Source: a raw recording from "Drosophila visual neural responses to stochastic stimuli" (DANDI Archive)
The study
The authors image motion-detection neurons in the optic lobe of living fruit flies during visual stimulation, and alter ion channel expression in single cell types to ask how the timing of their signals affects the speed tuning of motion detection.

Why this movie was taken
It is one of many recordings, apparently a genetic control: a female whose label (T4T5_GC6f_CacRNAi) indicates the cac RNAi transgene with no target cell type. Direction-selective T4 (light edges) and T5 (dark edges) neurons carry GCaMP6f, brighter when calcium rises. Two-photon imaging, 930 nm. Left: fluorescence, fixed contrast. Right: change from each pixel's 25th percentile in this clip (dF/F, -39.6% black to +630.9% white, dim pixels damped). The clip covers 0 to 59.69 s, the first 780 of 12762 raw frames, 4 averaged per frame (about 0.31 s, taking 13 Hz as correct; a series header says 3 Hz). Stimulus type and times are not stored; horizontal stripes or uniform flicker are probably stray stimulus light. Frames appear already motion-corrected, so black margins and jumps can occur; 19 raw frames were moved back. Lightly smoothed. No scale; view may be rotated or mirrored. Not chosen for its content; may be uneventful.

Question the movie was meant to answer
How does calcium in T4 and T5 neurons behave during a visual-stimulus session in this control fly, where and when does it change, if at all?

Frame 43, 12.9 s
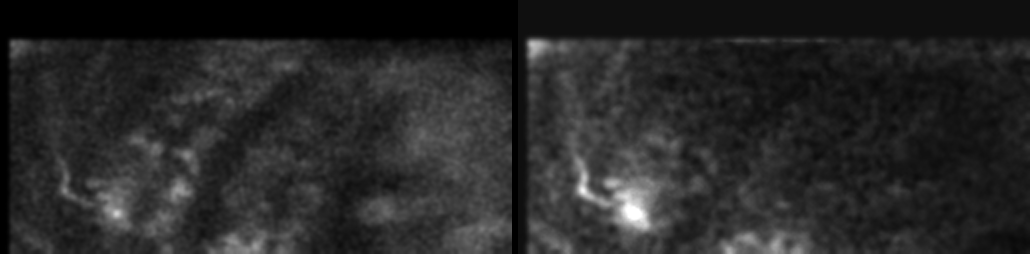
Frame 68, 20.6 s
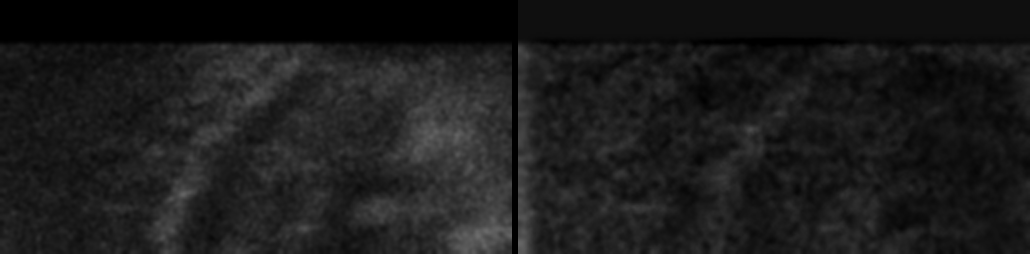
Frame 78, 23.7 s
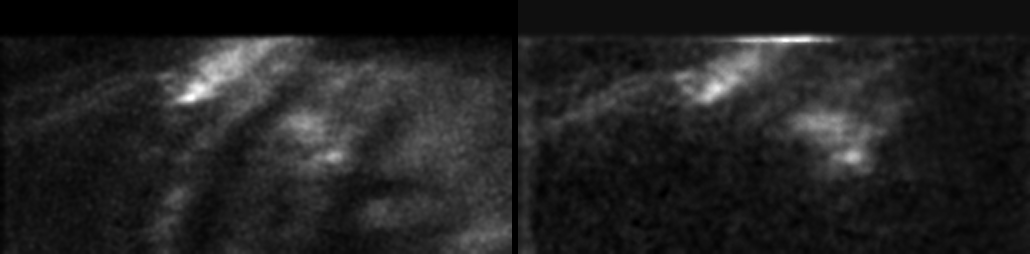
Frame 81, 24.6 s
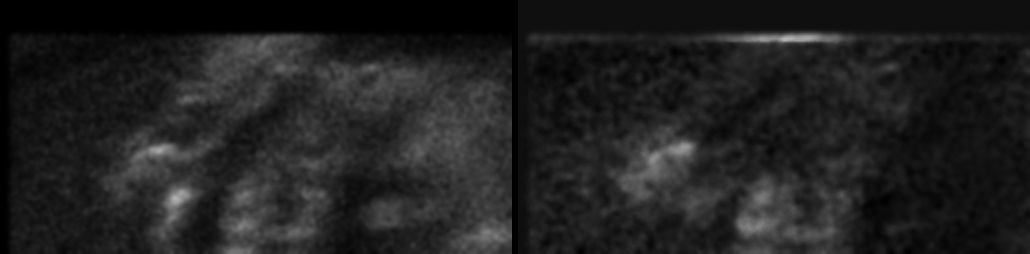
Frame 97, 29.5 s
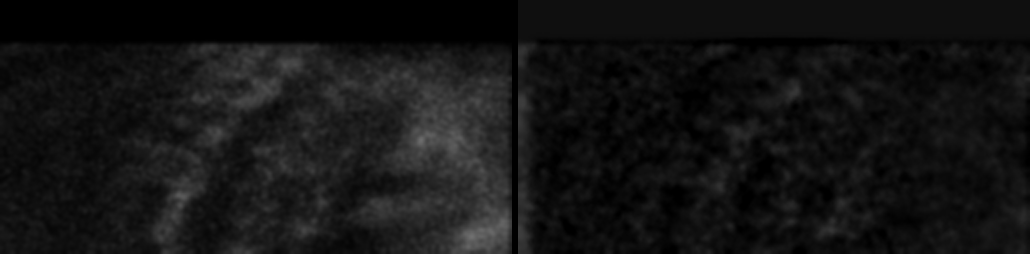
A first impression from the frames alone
The same bent fibre and corner patch light up in both light-edge sweeps, whichever way the edge moves, and in neither dark-edge sweep. Seen: a thin process with the same kink at the same place is bright at 12.6 to 12.9 s, late in the downward sweep, and at 33.5 to 34.5 s, early in the upward one. A patch at the field corner brightens both times (12.3 to 12.9 s and 33.8 to 34.5 s). Neither is evident at 24.6 to 25.5 s or 46.8 to 48.0 s, when the screen darkens; a different, long straight fibre shows then (22.2 to 23.7 s and 47.7 to 48.9 s). The timing suits the fibre serving the lower columns, which come last in one sweep and first in the other. Inference: it may be a light-edge (T4) neurite or bundle leading to a cell body in the corner. A single strongly direction-selective cell should not respond in both directions, so it would be either several subtypes fasciculating or a cell with weak direction selectivity. The notes linked the fibre to active columns but did not compare polarity and direction. Focus is a real confound: the straight fibre is also visible when columns are silent (28.9 s, 52.6 s), and a curved fibre appears near 37.2 to 37.8 s.

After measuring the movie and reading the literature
Fly fibre answers light edges, not dark
In one living fly, a thin kinked nerve fibre lit up in both of two light-edge sweeps that moved in opposite directions and in neither of two dark-edge sweeps, probably because light-edge and dark-edge motion cells send their fibres along separate, already known routes.

What was not tested comes first. No cell-type-specific driver, sparse label or full recording was available, so which cells form the fibre is inference. An unselected comparison of response maps across flies came out mixed.

T4 cells report light edges and T5 cells dark edges. Both end in the lobula plate, but T4 dendrites sit in the medulla and T5 dendrites in the lobula, so their fibres take different routes (PMC6797552; PMC4496578).

The first reader's observation holds in this fly. A kinked fibre brightens in 2 of 2 light sweeps and 0 of 2 dark sweeps (upper arm z 27.8 and 31.5 against 3.2 and 1.7), at the same place within 3 px. A corner patch behaves likewise (13.5 and 15.9 against 0.5 and 1.3). Dark sweeps drive the lower strip as strongly, and focus is matched. Two straight fibres prefer dark sweeps, one of them barely above its quiet range the second time. The lower arm reads z 8.0 in one dark frame beside those fibres, and the fibre and patch also brighten weakly at f32 or f123-126, when the screen is probably brightening. The path was drawn on light frames, which inflates the light values.

Generality is weaker. In rec_15982208 one light fibre and one dark fibre are separable, although the dark fibre reads z 5.1 in a light sweep; there and in rec_15982479 light and dark ridges have different angles. Across whole fibre wedges, same-polarity maps match best for both polarities only in the main movie, for one polarity in rec_15983222 (light) and rec_15982208 (dark), and for neither in rec_15982959 and rec_15982479. rec_15983222 scarcely responds to dark edges, and rec_15982661 shows another plane.

The explanation offered by the first reader needs changing. A cell body in the corner is unlikely, since T4 somata lie in lobula plate cortex; medulla dendrite is likelier. Responding to both directions does not require a weakly selective cell. Opposite light sweeps fill different depths of the strip in 4 of 4 flies measured, and opposite dark sweeps in 3 of 3 that respond, at agreeing depths. Different subtypes are therefore probably active, and several may share the fibre path; one axon cannot be told from a bundle here.

Averaging and smoothing cannot make this ridge but may merge fibres, and the excerpt holds only two sweeps per polarity. The result is mostly what known selectivity and known chiasm anatomy predict. I found no report of calcium separating these fibres, but only open papers were searched, and the source paper could not be read.

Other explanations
1) One T4 cell with weak direction selectivity: about 0.25. For: same kink within 3 px. Against: sweeps fill different strip depths. One axon cannot be told from a bundle. 2) Chance composition: different fibres happen to be in focus and no general tract separation exists: about 0.15. For: map test fails in 2 other flies. Against: known anatomy and 2 flies with polarity-specific angles. 3) Neurite to a cell body in the corner (first reader): about 0.15. T4 somata lie in lobula plate cortex, and the soma-like cluster in rec_15983222 is on the other side of the strips; not excluded for this fly. 4) Focus or motion: about 0.03; matched landmarks, correlation -0.02. 5) Stray screen light: about 0.02; diffuse, and flank-subtracted. 6) Weaker dark drive: rejected, strip equally bright. 7) Another labelled cell type: about 0.05, not testable. These are not all mutually exclusive.

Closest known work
Nearest, opened by passages: PMC6797552, EM of the second optic chiasm. Same: T4 in medulla-lobula plate bundles, T5 in lobula-lobula plate sheets, several columns per bundle, four T4 subtypes. Differs: fixed tissue, no activity. What is left as new is only the calcium signal in such fibres, in one fly clearly. PMC4496578 (opened by passages): T4 and T5 fibres as separate chiasm sheets; anatomy and evolution. PMC6338461 (opened by passages): T4/T5 connectome. PMC5047565 (opened by passages): calcium in T4/T5 terminals for motion direction; no chiasm fibres in the passages seen. PMC5582866 (abstract only): T4 ON and T5 OFF, four directional subtypes; no fibre tracts in the abstract.

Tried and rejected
Rejected: focus, weaker dark drive, stray light, wrong polarity (rec_15982661 background rises at f30-42 and f105-124 and falls at f70-88 and f157-170). Run for this revision: unselected wedge-map comparison and strip depth in other flies; the first came out mixed and narrowed the claim, the second supported it. The single-angle measure fails for light in the main movie (32 deg with R 0.1, 113 deg with R 0.43; dark is tight at 15 and 13 deg) and in rec_15982959 (light 3 and 149 deg, dark 6 and 15). Processing: an archive motion correction, averaging of 4 raw frames and 1 px smoothing cannot create a kinked ridge at one place in two separate sweeps, but can merge neighbouring fibres and hide their order. The excerpt is 780 of 12762 raw frames, hence two sweeps per polarity; it could exaggerate the contrast by chance. Single optical plane, not a projection.

